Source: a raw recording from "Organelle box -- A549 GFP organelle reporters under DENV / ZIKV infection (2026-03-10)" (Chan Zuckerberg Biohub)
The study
Live A549 human lung adenocarcinoma cells, each well carrying one GFP-tagged organelle marker (NPM1, H2BC21, ACTB, SLC3A2 or G3BP1), were imaged in 3D every 6 h on a spinning-disk confocal. There were two uninfected wells, one Dengue-infected and one Zika-infected well per marker.

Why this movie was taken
It is one of 16 fields of Zika-infected well D4, collected alongside Dengue (C4) and uninfected (A4, B4) fields with the same marker; it was not chosen for what it shows. Left panel: GFP-tagged SLC3A2, a plasma membrane marker, as a maximum projection that may not span the cells' whole depth, shown with gamma 0.7 and fixed contrast; the brightest parts can saturate. Right panel: label-free phase, reconstructed from brightfield, one plane of the same field. Scale 0.353 µm per pixel. Four frames, at 0, 6, 12 and 18 h after the first; filming began a few hours after virus was added, dose not given. No channel reports which cells are infected. Cells can move, divide or detach unseen between frames. Bleaching, drift and focus were not corrected. Fields of one well may overlap and are not independent replicates.

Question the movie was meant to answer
Do the plasma membrane marker, cell shape or cell number change over 18 h in a Zika-infected well, and if so, how does this compare with uninfected and Dengue-infected wells?

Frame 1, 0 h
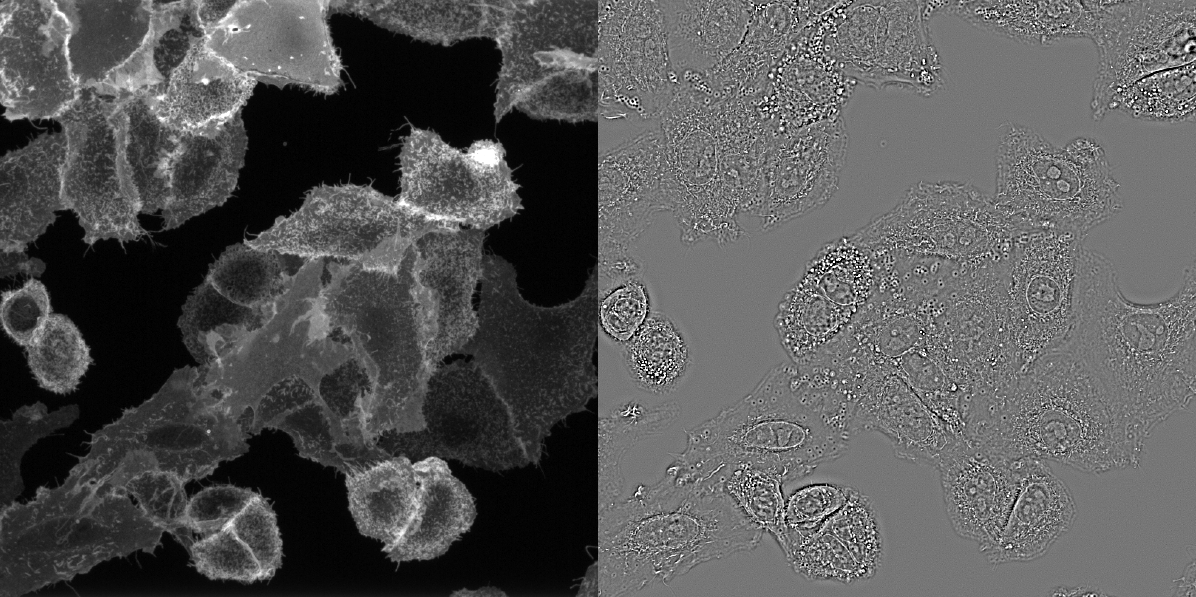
These A549 cells, an epithelial line from a human lung adenocarcinoma, display GFP-tagged SLC3A2 (CD98 heavy chain) on their surface. SLC3A2 spans the membrane once, escorts amino-acid transporters such as LAT1 and xCT to the surface, and binds β1 integrins, tying nutrient uptake to adhesion. Zika instead replicates on ER membranes and buds into the ER lumen, so any surface change would probably be indirect, through altered protein synthesis and secretion, stress, interferon signalling or death.

A few hours after virus addition, most cells are adherent and spread in islands with open space to grow into. SLC3A2 marks fine microvillus-like projections across cell surfaces, filopodia or retraction fibres at free edges, and contacts, where two membranes meet or overlap. Its level differs between neighbours, probably from reporter expression and cell height, so brightness cannot identify infected cells. Phase shows intact nuclei with nucleoli and granular cytoplasm, densest in a few compact cells. Several small, rounded pairs may be recent daughters or poorly spread cells. One cell carries an intensely SLC3A2-positive rounded body, perhaps a bleb or an attached dying fragment.

I see no widespread rounding or vacuolation; this is the field's starting point, though not a pre-infection baseline.

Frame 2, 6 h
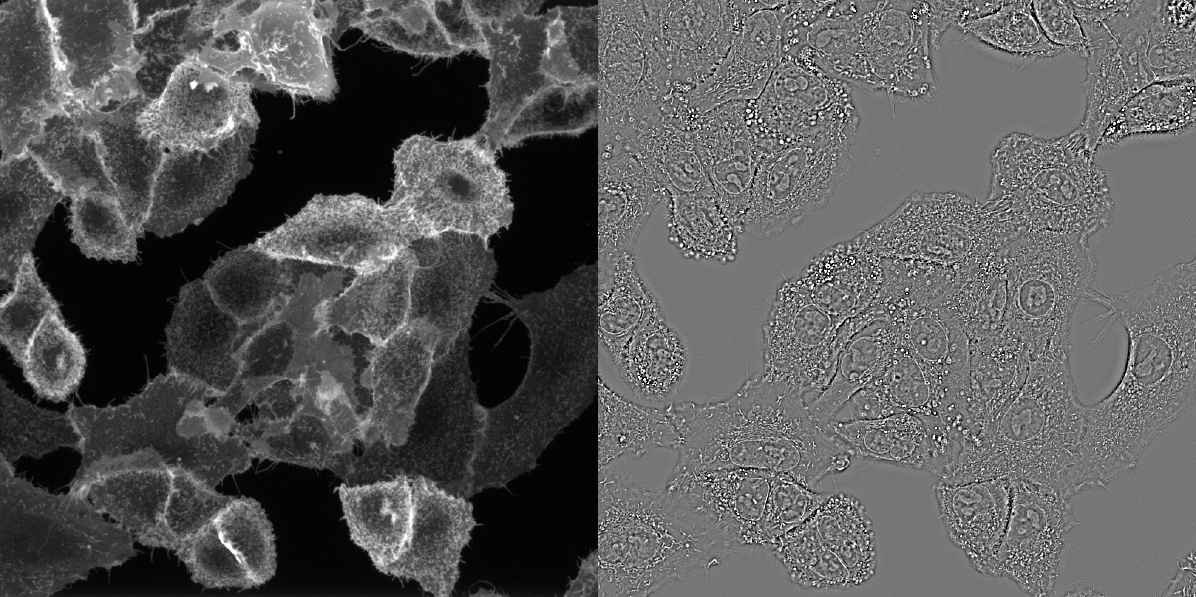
The cells are still adhering, spreading and rearranging, with no obvious cell loss and no widespread rounding. The small pair beside the upper-left island has gone from two rounded cells to a flatter couple sharing a broad contact, one stretched toward its neighbour. The granule-rich compact pair at the central island's edge has also flattened, which weakens a reading of early toxicity there. Broad SLC3A2-positive overlaps in the upper-left island have narrowed into junction lines, probably as neighbours slid off one another; a compact cell now at its tip could be a migrant or a daughter.

The large flat cell to the right of the central island has partly pulled away, opening a gap crossed by thin membrane strands, probably retraction fibres. The intense rounded body is gone, shed or resorbed, while its host stays spread. A few cells show new central SLC3A2 patches; the projection cannot separate surface folds from internal pools.

None of this needs infection to explain it.

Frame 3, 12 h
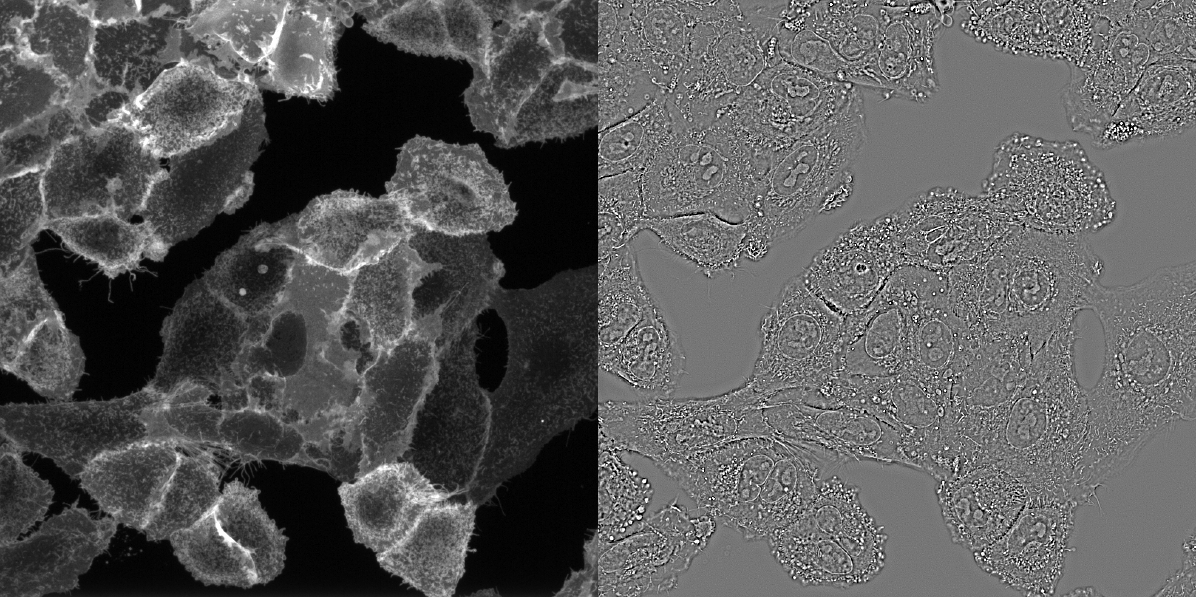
The cells are still moving and exchanging contacts, with no clear loss and no widespread rounding. The large flat cell beside the central island has re-spread against it, shrinking the gap from about 600 to 250 µm², so the earlier pull-away is reversing. The compact cell atop that island has lost its bridge to the upper-right group.

Along the island's lower edge, cells have elongated into a band; SLC3A2-positive fibres span the gap to the group below, probably retraction fibres left as bodies shifted. Inside the island, a smooth SLC3A2 sheet has broadened around a dark oval matching a nucleus in phase. This could be that cell's own lamella, with membrane over the nucleus lying above the projected planes, or a neighbour's lamella stopping at the nucleus.

One cell gains two small rounded SLC3A2-positive bodies, perhaps endocytic vacuoles or attached debris. Two smaller cells occupy the lower-left corner where one flat cell lay, by division or migration. A few cells look more granular, and the cell along the island's top edge now holds elongated, smooth-edged clear compartments beside its nucleus, possibly early vacuoles. One such cell cannot be assigned to Zika.

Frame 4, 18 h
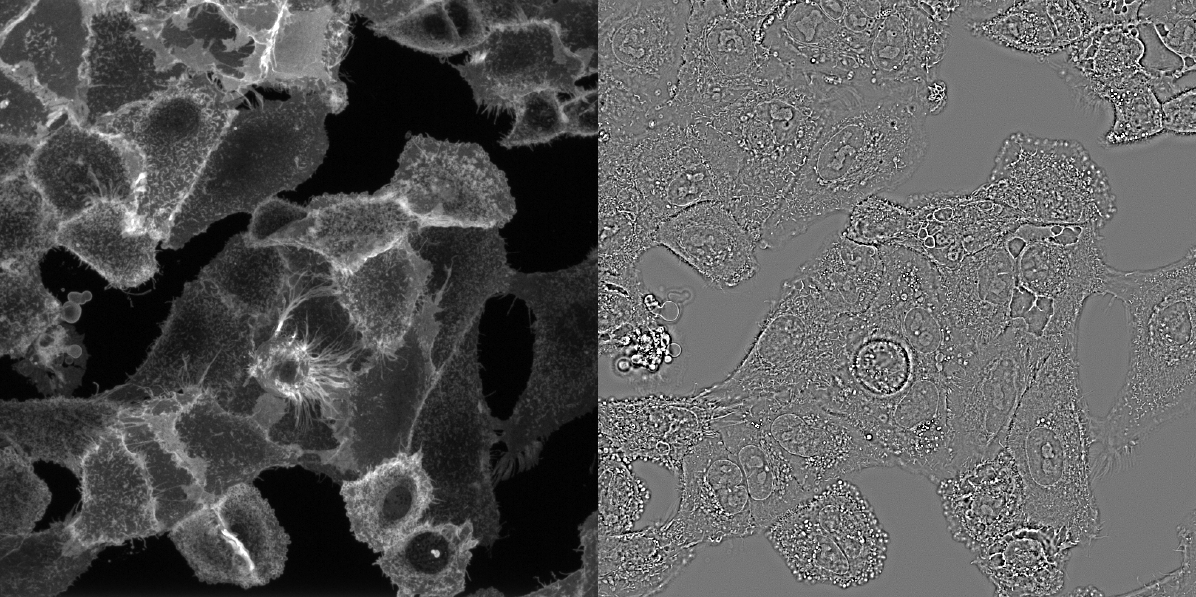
Several cells now contain or border smooth-edged clear compartments in phase, the most widespread new change: along the central island's top, beside a nucleus just below, in the upper-right group, and in crescents around a nucleus in the lower-right pair, whose cells look taller rather than rounded. The small ones in the top cell lie inside its outline without an SLC3A2 rim, which favours vacuoles not made of surface membrane; the large upper-right one borders a contact and could be an intercellular gap. ER-derived vacuoles are known from Zika infection of other cells [PMC6971992], but their origin here is untested.

The field also shows its first clear death. At the left edge, one of the paired cells has collapsed into a dense, fragmented body with SLC3A2-lined blebs, an apoptosis-like form that ordinary turnover could also produce.

Inside the central island a cell has rounded into a bleb-free sphere about 20 µm across, with SLC3A2-positive retraction fibres radiating from it. The smooth sheet has gone, so it was probably this cell's lamella, drawn in for mitosis, though no chromosome plate is resolved.

The upper-left island's flat cell now meets the central island. The large flat cell has pulled back again, reopening its gap to about 660 µm² and leaving fibres at its lower corner. Most cells remain spread.

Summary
SLC3A2 (CD98 heavy chain) carries amino-acid transporters to the cell surface and binds β1 integrins; here its GFP tag outlines the membrane as A549 cells spread, adhere and exchange contacts. Cell-covered area rises from about 67 to 78% of the field over 18 h. By 6 h small rounded pairs have flattened, while one large cell has partly pulled away from the central island over thin strands. That gap shrinks from about 600 to 250 µm² by 12 h, then reopens to about 660 µm² at 18 h. At 12 h, cells along the island's lower edge form an elongated band and one cell shows the first smooth-edged clear compartments in phase; by 18 h several cells contain or border them. Also at 18 h, the upper-left and central islands meet, a cell at the left edge shows an apoptosis-like collapse with SLC3A2-lined blebs, and another has rounded amid radiating fibres, probably entering mitosis. Most cells keep spread shapes and surface SLC3A2 throughout.

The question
Partly answered, using one further Zika field of the same well, one Dengue field and three uninfected fields. Mean SLC3A2 signal per covered area ends 7–17% below its 0 h level in the two Zika fields and the Dengue field, after an early rise in this one, but 2–23% above it in the three uninfected fields. This is only suggestive: each infection has one well, the infected fields began denser (57–67% covered against 31–46%), and focus and bleaching are uncorrected. In shape, clear compartments appear by 12–18 h in both Zika fields and in a cell pair of the Dengue field at 18 h, with none recognised in the uninfected fields. This points to a change in infected wells not specific to Zika, though density could contribute and infection is unmarked. Covered area rises in every field, so there is no collapse; cells were not counted, and movement across edges hides the balance of division and loss. One clear death here is too few to attribute: in another study wild-type A549 cells kept their confluency for six days after low-dose Zika, whereas cells lacking RIG-I died [PMC7349056].

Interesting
1. A smooth SLC3A2 sheet in the central island, seen from 0 to 12 h, is replaced by fibres radiating from the round cell at 18 h. It may have been that cell's own lamella, drawn in for mitosis while integrin adhesions held the fibres. Uninfected fields show similar round cells with radial fibres, so this need not involve infection. Moderate confidence; test with a DNA dye, minute-scale imaging and active β1-integrin staining.

2. Some clear compartments sit inside a cell's SLC3A2 outline without an SLC3A2 rim, here and more plainly in the second Zika field, favouring internal vacuoles over gaps between cells; the large one in the upper-right group may still be a gap. Zika causes ER-derived vacuoles in other cells [PMC6971992]. Moderate confidence that some are vacuoles, low for their origin; test with an ER marker, a fluid-phase dye and viral envelope staining.

3. A compact pair at the lower edge keeps an SLC3A2-rich contact from 6 to 18 h while others rearrange. It may be a stable daughter-cell junction, or simply two tall membranes seen edge-on. Uninfected fields hold similar pairs with bright contacts, so it is probably a normal feature of these cells. Test with E-cadherin co-imaging, 3D membrane normalisation and lineage tracking.

